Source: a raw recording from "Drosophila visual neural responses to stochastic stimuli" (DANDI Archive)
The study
The authors image neurons of the motion-detection circuit in the optic lobe of living fruit flies and alter ion channel expression in single cell types, to ask how the timing of excitatory and inhibitory inputs relates to the speed tuning of motion detection. Mi1 is one of the excitatory medulla inputs to T4, a direction-selective cell type for light edges.

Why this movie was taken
It is one of many recordings collected while flies viewed visual stimuli. This is a control female with no manipulation listed (Mi1_GC6f). Mi1 neurons express GCaMP6f, which brightens as calcium rises. One grey panel shows two-photon fluorescence (930 nm excitation). The clip is an excerpt (raw frames 1811-2590 of 11576), 4 raw frames averaged per movie frame: 195 frames, 0 to 59.69 s, about 0.31 s apart, assuming the stated 13 Hz rate (the series header says 3 Hz, taken to be an error). Averaging hides faster changes. What was shown during the clip, and when, is not stored. Horizontal stripes or uniform flicker are probably stray stimulus light. Stored frames appear already motion-corrected, so jumps or black margins may occur; bleaching is not corrected. Contrast is fixed, with 1 px smoothing. No scale is recorded; the picture may be rotated or mirrored. Nobody chose the clip for its content; it may be uneventful.

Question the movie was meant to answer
Does calcium-dependent fluorescence in Mi1 neurons of a control fly change over time during a visual stimulus session, and if so, where and how fast?

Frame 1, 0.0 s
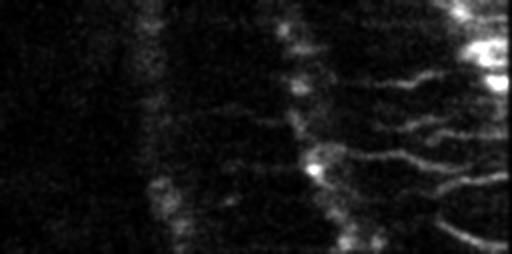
Mi1 neurons carry the ON (brightening) signal through the medulla, one cell per visual column, and this frame catches them in an uneven starting state. In earlier work, light hyperpolarises L1 and lowers glutamate on Mi1 dendrites in M1 and M5, and Mi1 calcium rises; relief from GABA as well as glutamate shapes this ON selectivity (PMC6845231). Mi1 then releases acetylcholine onto T4 dendrites in layer M10. Mi1 arbors are known in M1, M5 and M9–10, with somata in the outer cortex.

Here the very bright bodies at one edge, one with a dark, nucleus-like centre, are probably somata, and the wavy processes leading inward from that side are probably their cell-body fibres. They run toward a beaded layer of arbors, and faint, thin neurites continue to a dimmer second layer. If that reading is right, these layers are probably M1 and M5, but M5 and M9–10 cannot be excluded.

The recording asks whether GCaMP6f calcium signals in these arbors follow visual input, and how quickly. Now one swelling in the beaded layer stands out above its neighbours, while the deeper layer is weak. A single frame cannot separate higher calcium from more indicator, denser membrane or better focus, so this pattern is only a baseline. The bright somata may likewise simply hold more indicator.

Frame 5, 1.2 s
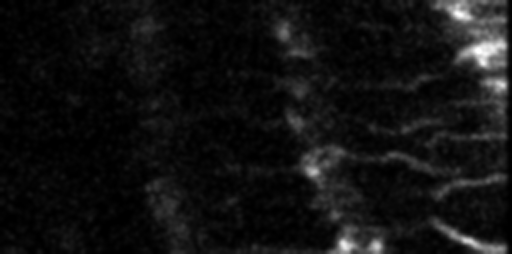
The Mi1 population shows no calcium event that can be separated from brain movement over this interval. Somata, cell-body fibres and both arbor layers dim together within 0.3 to 0.6 s, recover at 0.9 s and fade again by 1.2 s. The bright swelling in the beaded layer follows this same course, so its earlier prominence is not evidence of a local response.

A shared flicker stimulus could drive many columns together, and GCaMP6f is fast enough to follow changes over a few hundred milliseconds. But the somata also change outline, the large one losing its dark, nucleus-like centre, and some fibres show different stretches. The two swellings and the fibre at the lower margin are instead as bright as or brighter than at the start. The brain is therefore probably shifting or tilting slightly through the focal plane, perhaps with the fly's own movements. A real calcium change may be mixed in, most plausibly in the arbors, where Mi1 has its synapses.

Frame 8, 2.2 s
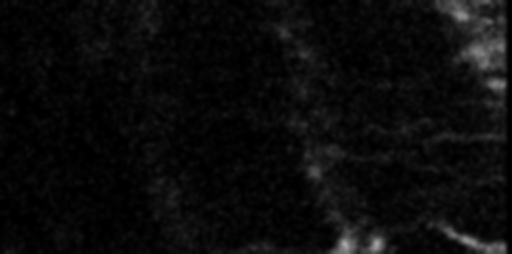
Mi1 somata, cell-body fibres and both arbor layers fade again and are mostly at their dimmest yet by 2.2 s, but this still looks more like tissue moving through focus than falling calcium. The large soma dims stepwise and loses its sharp outline. In the beaded layer only the middle stretch partly recovers at 1.8 s before falling back, while the bright swelling and the upper beads simply keep fading.

Neighbouring fibres also disagree. One upper fibre is almost gone by 1.5 s, and another fades mainly between 1.8 and 2.2 s, while the straight fibre between them stays traceable. A thin neurite linking the two layers shows best at 1.8 s, as if a different stretch had entered the plane. The pair of swellings and the lowest fibre stay comparatively bright, which fits a tilt better than uniform dimming.

A drop in Mi1 calcium, for example after light decrements, could contribute. However, the synaptic arbors show no change distinct from the fibres and somata, so no visual response can be claimed.

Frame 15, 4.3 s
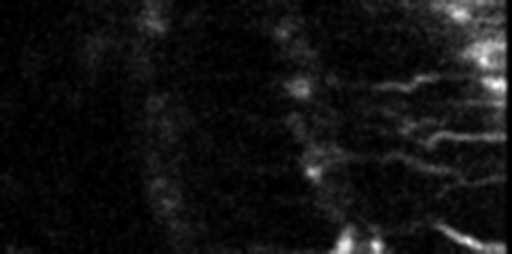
The Mi1 neurons brighten twice in this interval, once locally and once together, and refocusing of the tissue explains both better than a shared calcium rise. The first rise, at 3.1 to 3.4 s, is selective: the lower soma, two straight cell-body fibres, the fibre above the lowest one and one upper bead gain signal, and the lower straight fibre is brighter at 3.4 s than at 4.3 s. It fades by 3.7 to 4.0 s. Between 4.0 and 4.3 s, somata, most fibres, the beaded layer and, more weakly, patches of the deeper layer all gain, and the kinked upper fibre becomes sharp.

Neighbouring fibres take turns: the fibre above the lowest one is clear at 3.1 to 3.7 s while the one above it is nearly lost, then that upper one reappears at 4.0 to 4.3 s. The pair of swellings at the lower margin fades by 3.1 s and recovers by 4.0 to 4.3 s. Different stretches of cells are probably entering the plane.

Two beaded-layer swellings now stand out, as an ON input to their columns could produce. With fibres and somata brightening in the same 0.3 s step, that remains a guess.

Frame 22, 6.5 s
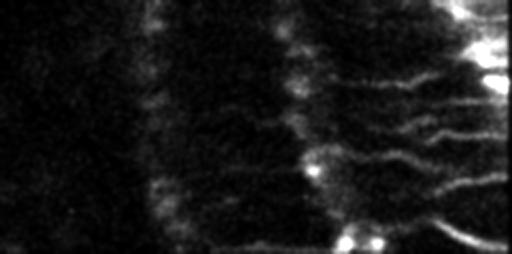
The Mi1 population keeps brightening until 4.6 to 4.9 s, fades, and then returns to its brightest yet, a mix that still favours tissue moving through focus over a shared calcium rise. Somata, most fibres and both arbor layers reach a low at 5.5 to 5.8 s, then climb within about 0.7 s. By 6.5 s the somata exceed even their starting level. The kinked upper fibre only regains its 4.6 s strength, whereas the fibre just above the lowest one has become much clearer.

Fibres also fade out of step: at 5.5 s the fibre feeding the lower bright swelling persists while the straight and wavy ones above it nearly vanish. The lowest cell goes its own way. Its fibre and paired swellings brighten through 4.9 s and barely dip, and by 5.5 s the fibre can be followed as an arch to the swellings, with a faint process continuing inward from them. They are probably its outer arbor and axon.

More beads now appear in both layers, with faint neurites between them, probably repeated columnar arbors entering the plane. The upper swelling that stood out at 4.3 s is among several bright ones. A calcium contribution to the final rise remains possible.

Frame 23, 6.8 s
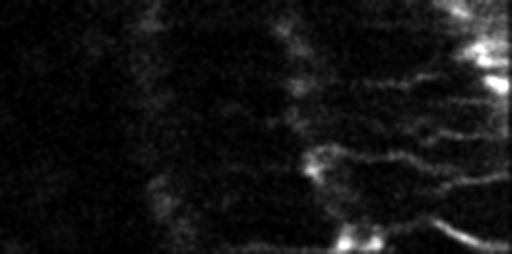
The brightening of the Mi1 population does not last: within one 0.3 s step most somata, fibres and arbors in both layers dim again. GCaMP6f can fall substantially in that time, so speed alone does not exclude calcium clearance, but the pattern again suits tissue slipping through the focal plane.

The large soma loses much of its filled-in signal, leaving two bright patches, while the soma just below stays bright. The kinked upper fibre and those beneath it become faint and broken, yet the fibre feeding the lower bright swelling dims much less. That swelling loses its compact bright core while the curved neurite joining it stays clear, as if a different part of the same arbor were now sampled. The paired swellings also change outline.

Such a brief rise, shared with somata and fibres, weakens the case for a calcium contribution at 6.5 s, though a small arbor signal could still be hidden.

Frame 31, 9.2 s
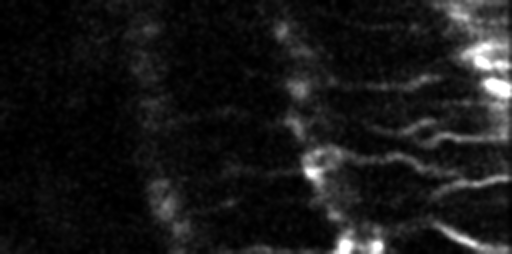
The Mi1 neurons do not stay dim but brighten again and again, at 7.4 s, more weakly at 8.0 s, and most strongly at 9.2 s. At 7.4 s the lower soma is slightly brighter than at 9.2 s, and the lower bright swelling nearly as bright. With the rises at 4.6 and 6.5 s this gives gaps of 0.6 to 1.9 s, too uneven for a simple rhythm. They could come from changing visual drive or from brain movement.

Movement still has better support. Between the rises the paired swellings, the lowest fibre and the lower bright swelling stay bright while other fibres fade. At 9.2 s two neighbouring kinked cell-body fibres sharpen abruptly, the upper one having been nearly lost at 8.9 s, while the paired swellings and lowest fibre hardly change. The large soma recovers only partly.

The lower bright swelling now lengthens, beads appear beyond it, and thin neurites between the layers become traceable. These are probably further stretches of columnar arbors entering the plane. Calcium entry could add to the arbor signal, but it has no time course separate from the fibres.

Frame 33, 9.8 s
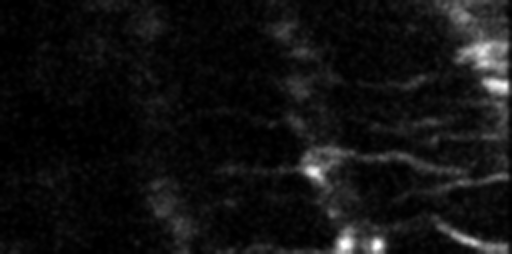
The rise in the Mi1 population at 9.2 s fades within 0.6 s, but not in every cell, again more like tissue crossing the focal plane than calcium being cleared everywhere. The upper arbors in both layers weaken by 9.5 s, and the lower soma and kinked cell-body fibres fall in the same step, so the arbors do not lead. The large soma drops mainly between 9.5 and 9.8 s. One cell runs later: the fibre feeding the lower bright swelling, and the thin neurite leaving it toward the deeper layer, are brightest at 9.5 s.

By 9.8 s the lower kinked fibre is broken into fragments, whereas the feeding fibre and thin neurite remain traceable. The fibre just above the lowest one dims yet can now be followed further inward, as expected if the plane crosses it at a new depth or angle. A wider dark margin beside the somata also suggests a sideways shift corrected after recording.

Fibre, arbor and neurite lagging together is what one column responding on its own would give, but a better fit of that cell to the plane would do the same. No visual response can be separated.

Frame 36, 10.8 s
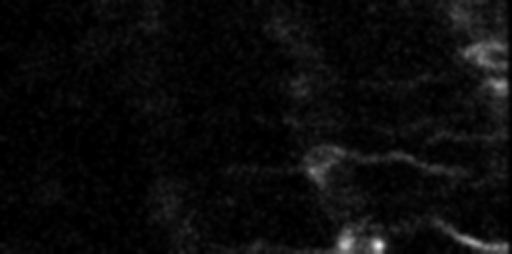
The Mi1 population dims further, mostly after 10.2 s, and loss of focus still explains this better than a shared fall in calcium. At 10.2 s the somata hold their signal and some upper beads look slightly clearer, too small a change to call a response. Somata, fibres and both arbor layers then weaken over two steps.

The large soma goes from a filled patch to a rim around a dark centre. GCaMP6f is largely kept out of the nucleus, so the plane now probably cuts through the nucleus rather than the cytoplasm above or below it. The fibre just above the lowest one, clear at 9.8 s, nearly disappears, whereas the lowest fibre stays easy to follow.

The lower bright swelling loses its core between 10.5 and 10.8 s, leaving a faint looped outline, while its feeding fibre dims less. Calcium clearance in that arbor could do this, but the swelling also lost its core at 6.8 s amid similar refocusing, so that remains a guess.

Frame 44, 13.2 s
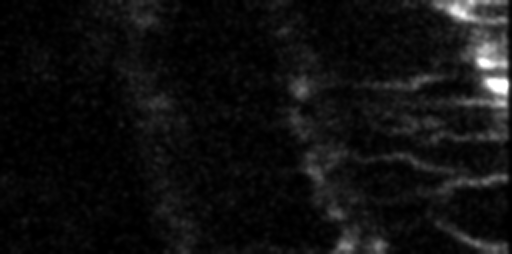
The Mi1 neurons show opposite changes in different places, the clearest sign so far that the imaged plane is moving through the tissue. From 11.7 s the lower soma brightens, with a brief dip at 12.6 s, and a straight cell-body fibre, the outermost somata and the fibre above the lowest one emerge. The paired swellings and lowest fibre fade until 12.9 s, and the looped swelling with its feeding fibre is nearly lost by 12.3 s. The large soma's rim blurs into a patch, probably as the plane leaves the nucleus. Mi1 columns seeing different light levels could diverge too, but would not change soma outlines this way.

Between 12.9 and 13.2 s the kinked upper fibre, the feeding fibre and beads in both layers brighten together. The bead at the inner end of the kinked fibre rises with it, so they may belong to one cell. Calcium could contribute here, but fibres and arbors again share the step. This rise comes 4 s after the one at 9.2 s, whereas earlier ones were 0.6 to 1.9 s apart, so the shared rises still follow no simple rhythm, although an irregular stimulus remains possible.

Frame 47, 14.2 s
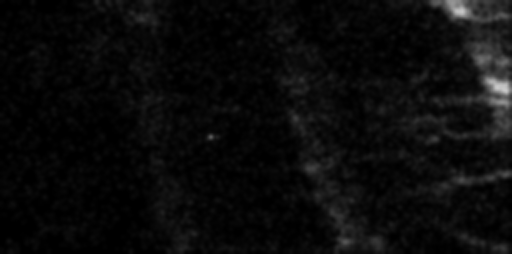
The rise at 13.2 s in the Mi1 population fades within 0.3 s, and the unsteady decline that follows again looks more like tissue crossing the focal plane than calcium clearing. The kinked upper fibre, the feeding fibre, the bead at the kinked fibre's inner end and the paired swellings all dim at 13.5 s. At 13.8 s the feeding fibre and paired swellings partly return while the kinked fibre and its bead only hold level. All weaken further by 14.2 s, when only a short piece of the kinked fibre remains.

Other parts of the cells follow different courses. The large soma loses more than half its signal, the soma below it only about a third. The fibre above the lowest one remains easy to trace. Between the straight fibre and the feeding fibre, a hazy patch resolves by 14.2 s into separate thin, curved strands, as if a new depth had come into focus.

The bead and kinked fibre dim together, but shared refocusing could cause this, so it adds little to the idea that they belong to one cell. Falling calcium may contribute in the arbors, but they show no separate time course.

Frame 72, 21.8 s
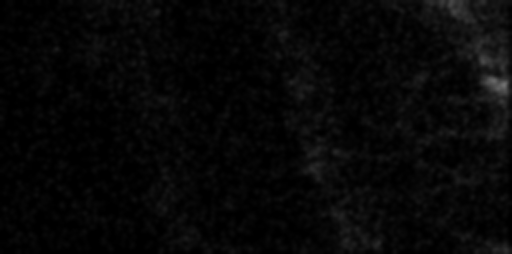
Different Mi1 cells take turns being visible before nearly all fade. At 14.5 to 15.1 s the lower straight fibre, the wavy fibre, a middle stretch of the beaded layer and a thin neurite inward from it are clear together, and a round hazy patch shows beyond the deeper layer, possibly M9–10. The lowest cell's paired swellings are nearly lost by 15.7 s. The fibre just above the lowest one is clear until 15.7 s, weakens at 16.3 s, returns briefly near 17 s and is lost by 17.8 s. By then the feeding fibre has emerged beside it, and by 19.7 s it can be followed into the lower swelling, whose core is bright again.

That swelling and fibre brighten while neighbouring cells dim, as a single-column ON response could do. A new depth entering the plane would give the same result, and the two cannot be separated here.

Both somata fade unevenly, recovering at 16.9 s and at 19.7 to 20.0 s, and the lower one again at 20.9 s. By 21.8 s both somata, most fibres and both arbor layers are faint. Bleaching alone would not allow those rebounds or so quick a final drop; falling calcium could contribute but cannot be separated from defocus.

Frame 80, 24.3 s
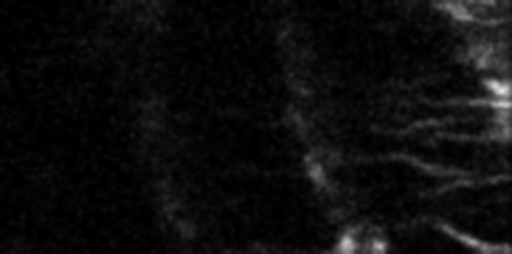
The Mi1 cells return over about 2 s, one set after another. Somata and cell-body fibres lead: the straight fibre emerges in steps from 22.2 s, and it peaks with the lower soma and outer somata at 23.4 s, then declines. These were also the parts that stayed clear near 15.5 s. The lowest fibre and paired swellings rise from 22.8 s and are still brightening at 24.3 s, while most of the beaded layer stays weak.

Between 24.0 and 24.3 s the feeding fibre and lower swelling brighten as the lower soma hardly changes, and a separate wavy fibre appears above them. This repeated pairing supports the swelling and feeding fibre belonging to one cell, which had last been bright near 19.7 s while the straight fibre was weaker. Two groups of cells may thus be alternating, either because the plane moves back and forth between them or because their columns receive light at different times. New fibres appearing beside the bright ones fit a new depth, but a calcium rise filling those cells would reveal them too.

The recovery also shows that the fade at 21.8 s was reversible, not lasting bleaching or loss of indicator.

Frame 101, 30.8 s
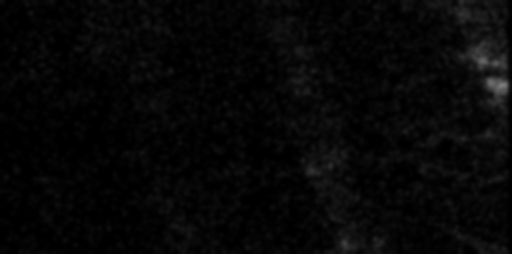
One Mi1 neuron now shows nearly its whole columnar layout before the population fades. After a dip at 24.6 s, the feeding fibre, the lower swelling, a thin neurite and a patch of the deeper layer form one traceable path, brightest at 25.8 to 26.2 s, with a hazy patch still deeper at the same moment. Mi1 is known to arborise in M1, M5 and M9–10, so three successive levels support reading the two main layers as M1 and M5, with M9–10 probably beyond.

This is the third time this cell has led, after about 10 and 19 s, with the straight fibre and outer somata strongest in between, near 15 and 23 s. A cycle of 8 to 9 s could come from a repeating visual stimulus reaching that column, or from the plane swinging between depths. Brightening of its cell-body fibre does not exclude calcium, because the signal could spread along the whole cell.

Most cells fade sharply at 27.1 s, yet the path, paired swellings and lower soma partly return at 28.3 s. At 29.2 to 29.5 s the lower soma holds its signal while the arbors weaken, which argues against a shared calcium fall. By 30.8 s the lowest fibre and paired swellings are nearly lost, as they were before 22 s.

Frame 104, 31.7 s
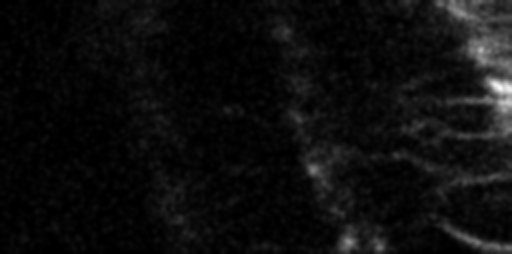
The Mi1 population returns within about 0.6 s, and the imaged plane moving back into the tissue explains this better than calcium entry. Little changes up to 31.1 s. Somata, the straight fibre, part of the feeding fibre, the lowest fibre and the core of the lower swelling then brighten together by 31.4 s, and most gain further by 31.7 s. The dark margin beside the somata disappears in the same step as the first rise, so a sideways shift of the brain ended just as the signal came back.

By 31.7 s the strongest signal is in the lower soma and cell-body fibres, several sharp at once, whereas the beaded layer recovers modestly and the deeper layer stays faint. The straight fibre, which gained most, had also led near 15 and 23 s, so its set of cells is returning after about 8 s. The lower swelling's core and the paired swellings brighten too, so added calcium cannot be excluded. The fade at 30.8 s was, again, reversible.

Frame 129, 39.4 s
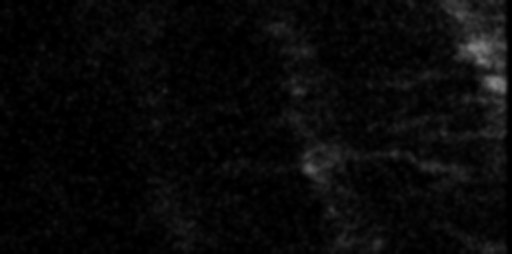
Two sets of Mi1 processes replace one another again, continuing the slow alternation. The straight fibre's set leads first, with somata and outer somata peaking at 32.6 s while the lower swelling fades and its feeding fibre is nearly lost by 33.8 s. The paired swellings and lowest fibre brighten from 34.5 s and still stand out at 35.7 s, when the somata blur and the straight fibre almost vanishes.

By 36.0 to 36.9 s the other set returns: the feeding fibre, the swelling's core, beads in both layers and two thin, roughly parallel neurites joining the layers, probably from separate columns. Somata peak at 36.6 s, the core at 36.9 s, and a weak hazy patch reappears beyond the deeper layer as at 26 s. This cell has now led four times, about 9 to 10 s apart. ON drive repeating at that interval could do this, and so could a plane moving between two depths.

After a partial return at 38.2 to 38.5 s, most signal fades by 39.4 s. The lower swelling persists as a ring with its feeding fibre, while the paired swellings and lowest fibre nearly disappear. The dark margin beside the somata returns from 36.9 s and widens by 39.1 s, so movement accompanies at least part of the swap.

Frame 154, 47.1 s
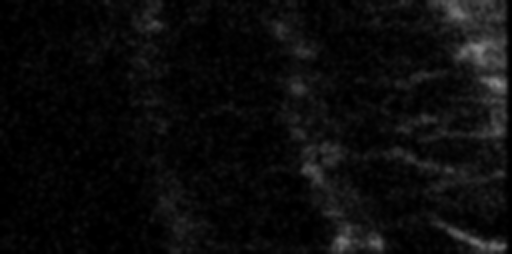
The Mi1 cells swap again, the straight fibre's set leading near 42 s and the feeding fibre's set returning by 47 s, so the alternation of about 10 s continues. The lower soma, outer somata and the adjoining straight fibre, probably the lower soma's own, climb from 41.5 s and flare at 42.5 s, then collapse by 43.4 s. The arbors are hazy and the feeding fibre is lost by 43.1 s.

The lower straight fibre, lowest fibre and paired swellings emerge from 43.7 to 44.0 s, fade by 45.5 s and sharpen abruptly at 45.8 s, when the lower soma also jumps. By 47.1 s beads in both layers sharpen and the paired swellings brighten while the lower soma dims, and the feeding fibre and familiar loop return.

The brain's sideways position follows this only partly. The dark margin beside the somata is absent during the flare and wide at 47.1 s, but it has already reappeared by 44.3 s, while the feeding fibre is still lost. A revisited depth therefore remains possible without being shown, and an ON-driven calcium rise in that column would also bring back fibre, loop and beads together.

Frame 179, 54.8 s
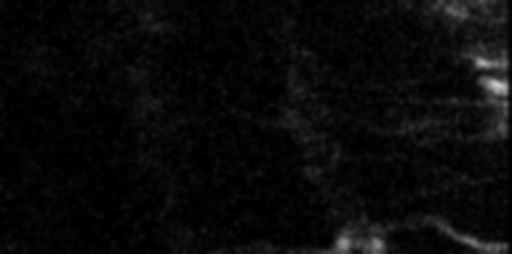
The lowest Mi1 cell now stands almost alone while most others are faint. By 51.7 s its cell-body fibre again arches inward to the paired swellings, probably its outer arbor, and a faint process continues inward from them along the margin, probably its axon heading deeper. The same layout was stronger at 5 to 9 s, so this is a cell returning rather than one newly exposed.

This follows a dip across somata, fibres and arbors at 48.3 to 48.9 s and returns at 49.5 and 50.8 s in which the feeding fibre is sharp. A shared calcium fall could contribute, but the fibres dim as much as the arbors. The feeding fibre is nearly lost by 52.3 s as the paired swellings brighten and the straight fibre reappears, the same exchange as near 23, 33 and 42 s. A visual drive reaching columns in turn, or a repeated tilt of the plane, would fit.

The lower soma flares at 53.5 and again at 54.5 s while the large soma narrows to a strip, and such a change of outline does fit refocusing. At 54.8 s the dark margin is back without the feeding fibre, so sideways position is not a full guide to what is visible.

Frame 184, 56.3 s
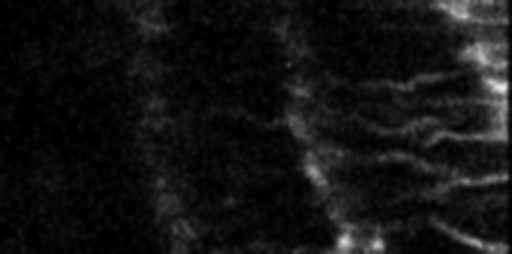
The Mi1 population returns over about 1.5 s, one cell after another, rather than as a single shared calcium rise. A wavy fibre in the middle strengthens first, from 55.1 s, with a bead in the outer layer and a thin neurite that reaches the deeper layer by 55.4 to 55.7 s. These probably form one column, seen from cell-body fibre to its second arbor. The kinked upper fibre follows from 55.7 s, and by 56.3 s several fibres are sharp together, while the large soma has widened from a strip to a patch. The changed soma outline fits a slow drift back through focus.

The lowest cell is mixed: its arch to the paired swellings becomes harder to follow after 55.4 s, while the swellings and outer fibre brighten.

Beads gain strongly between 56.0 and 56.3 s, especially low in the outer layer, where the core of the lower swelling doubles, as ON input could produce. Its feeding fibre and the other fibres sharpen in the same step, which either refocusing or calcium rising throughout each cell could cause, so a calcium contribution remains unproven.

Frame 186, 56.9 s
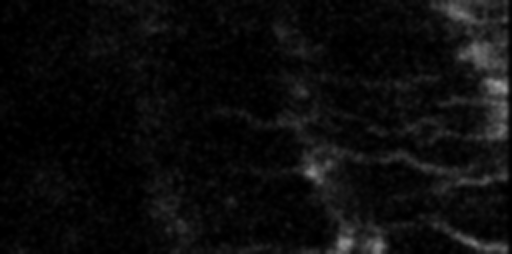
The Mi1 population gains slightly more until 56.6 s and then loses about a third of its signal in one 0.3 s step. At 56.6 s somata, the straight fibre, the feeding fibre and the core of the lower swelling are still rising, and only the kinked upper fibre and its bead have begun to fade. By 56.9 s somata, most fibres and both arbor layers drop together, the deeper layer keeping a weak trace.

The feeding fibre becomes continuous into the lower swelling, which opens into its familiar loop, and a faint neurite leaves it toward the deeper layer, clearest at 56.6 s. A weak hazy patch shows beyond that layer at the same time, as it did when this cell was bright near 26 and 37 s. The thin neurite of the column above also lengthens, and the lowest cell's arch to the paired swellings returns with the faint process beyond.

This cell is again coming forward about 10 s after its last turn. The sudden fall shared by somata, fibres and arbors suits refocusing. The cell's own return could be calcium filling its whole length or a better fit to the plane, so no distinct visual response can be claimed.

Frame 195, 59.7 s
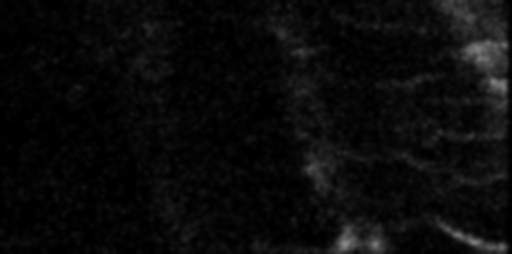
The Mi1 population dips, flares briefly at 58.8 s and falls again, and refocusing remains a better explanation for this quick, shared flare than a calcium transient. Somata, fibres and both arbor layers are dimmest at 58.2 s. They begin to rise at 58.5 s, and at 58.8 s compact beads and patches return in both layers, as ON input could produce, but somata and several cell-body fibres rise in the same steps and lose much of the gain by 59.1 s.

The return is also selective: the lower swelling regains its loop and faint inward neurite, while the thin neurite of the column above, clear at 56.9 s, does not come back clearly. By 59.7 s the large soma and kinked upper fibre partly recover while the feeding fibre stays weak and the swelling blurs, which fits a different depth.

Over this minute, Mi1 fluorescence flickered everywhere within 0.3 s to several seconds. Beneath that, the feeding fibre's cell and the straight fibre's set alternated, each leading about every 10 s. The slow alternation is the best candidate for visually driven calcium. Without stimulus timing or a movement reference, it cannot be separated from a swinging focal plane.

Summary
Mi1 neurons relay ON signals through the medulla. In earlier work, light lowers glutamate from L1 onto Mi1 and Mi1 calcium rises, with GABAergic inhibition also shaping the response (PMC6845231); Mi1 then drives T4. Here somata send cell-body fibres to a beaded arbor layer, probably M1, and thin neurites continue to a weaker one, probably M5. Hazy patches beyond it (15 and 26 s) may be M9–10.

Two kinds of change overlap. Somata, fibres and arbors flickered together within 0.3 to 1 s, with rises at 4.6, 6.5, 7.4, 9.2, 13.2, 36.6, 56.6 and 58.8 s and reversible fades near 21.8, 30.8, 43.4 and 58.2 s. Soma outlines changed too, so tissue moving through focus probably dominates this. Beneath it, cells took turns about every 10 s: the lower swelling with its feeding fibre and inward neurite led near 10, 19, 27, 38, 48 and 58 s, and the straight fibre and outer somata near 4, 15, 23, 34, 43 and 54 s. Most structures also lost about half their signal between 10 and 16 s and never regained their early level for long. A fall that then levels off suggests a lasting shift of depth or lower calcium more than steady bleaching.

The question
The movie answers this partly. Mi1 fluorescence clearly changes in somata, fibres and both arbor layers, within one 0.3 s step (4.0–4.3, 6.5–6.8, 56.6–56.9 s) and in a cell-by-cell cycle of about 10 s. The fast changes are no evidence of calcium, since arbors, fibres and somata step together. The cycle is the best candidate for a visual response: fibre, arbor and neurite of one cell share its timing, neighbours differ, and four other control recordings of the study, one from this fly, also cycle at about 10 s. Against this, soma outlines and the brain's sideways shift follow the cycle in part, so a rhythmic change of focus could produce some or all of it. Without stimulus timing or a movement reference, a response is neither shown nor excluded.

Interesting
1. The cycle of about 10 s suggests a pacemaker outside the fly, perhaps a repeating stimulus that reaches columns in turn. The rhythm is fairly secure, its cause is not. Aligning it to stimulus records, with a calcium-insensitive red marker in the same cells, would decide.

2. The lowest cell follows a slower course. Its arch, paired swellings and inward process are strongest at 5 to 9 s, nearly lost from 16 to 22 s and clear again at 52 s. Tilt is likelier than column-specific calcium (moderate confidence). Volumetric imaging would test it.

3. The lower swelling alternates between a bright core and a loop (6.5, 10.8, 39.4 s), and a hazy deeper patch brightens with it (26, 37, 56.6 s). They may be the M1 and M9–10 arbors of one Mi1 cell. The shared timing is seen; the identity is a guess. Labelling single cells could settle it. If movement follows the fly's behaviour, state might also alter Mi1 activity, as octopamine does in a fly motion-sensitive neuron (PMC4443275); that is speculative, and filming the fly would help.

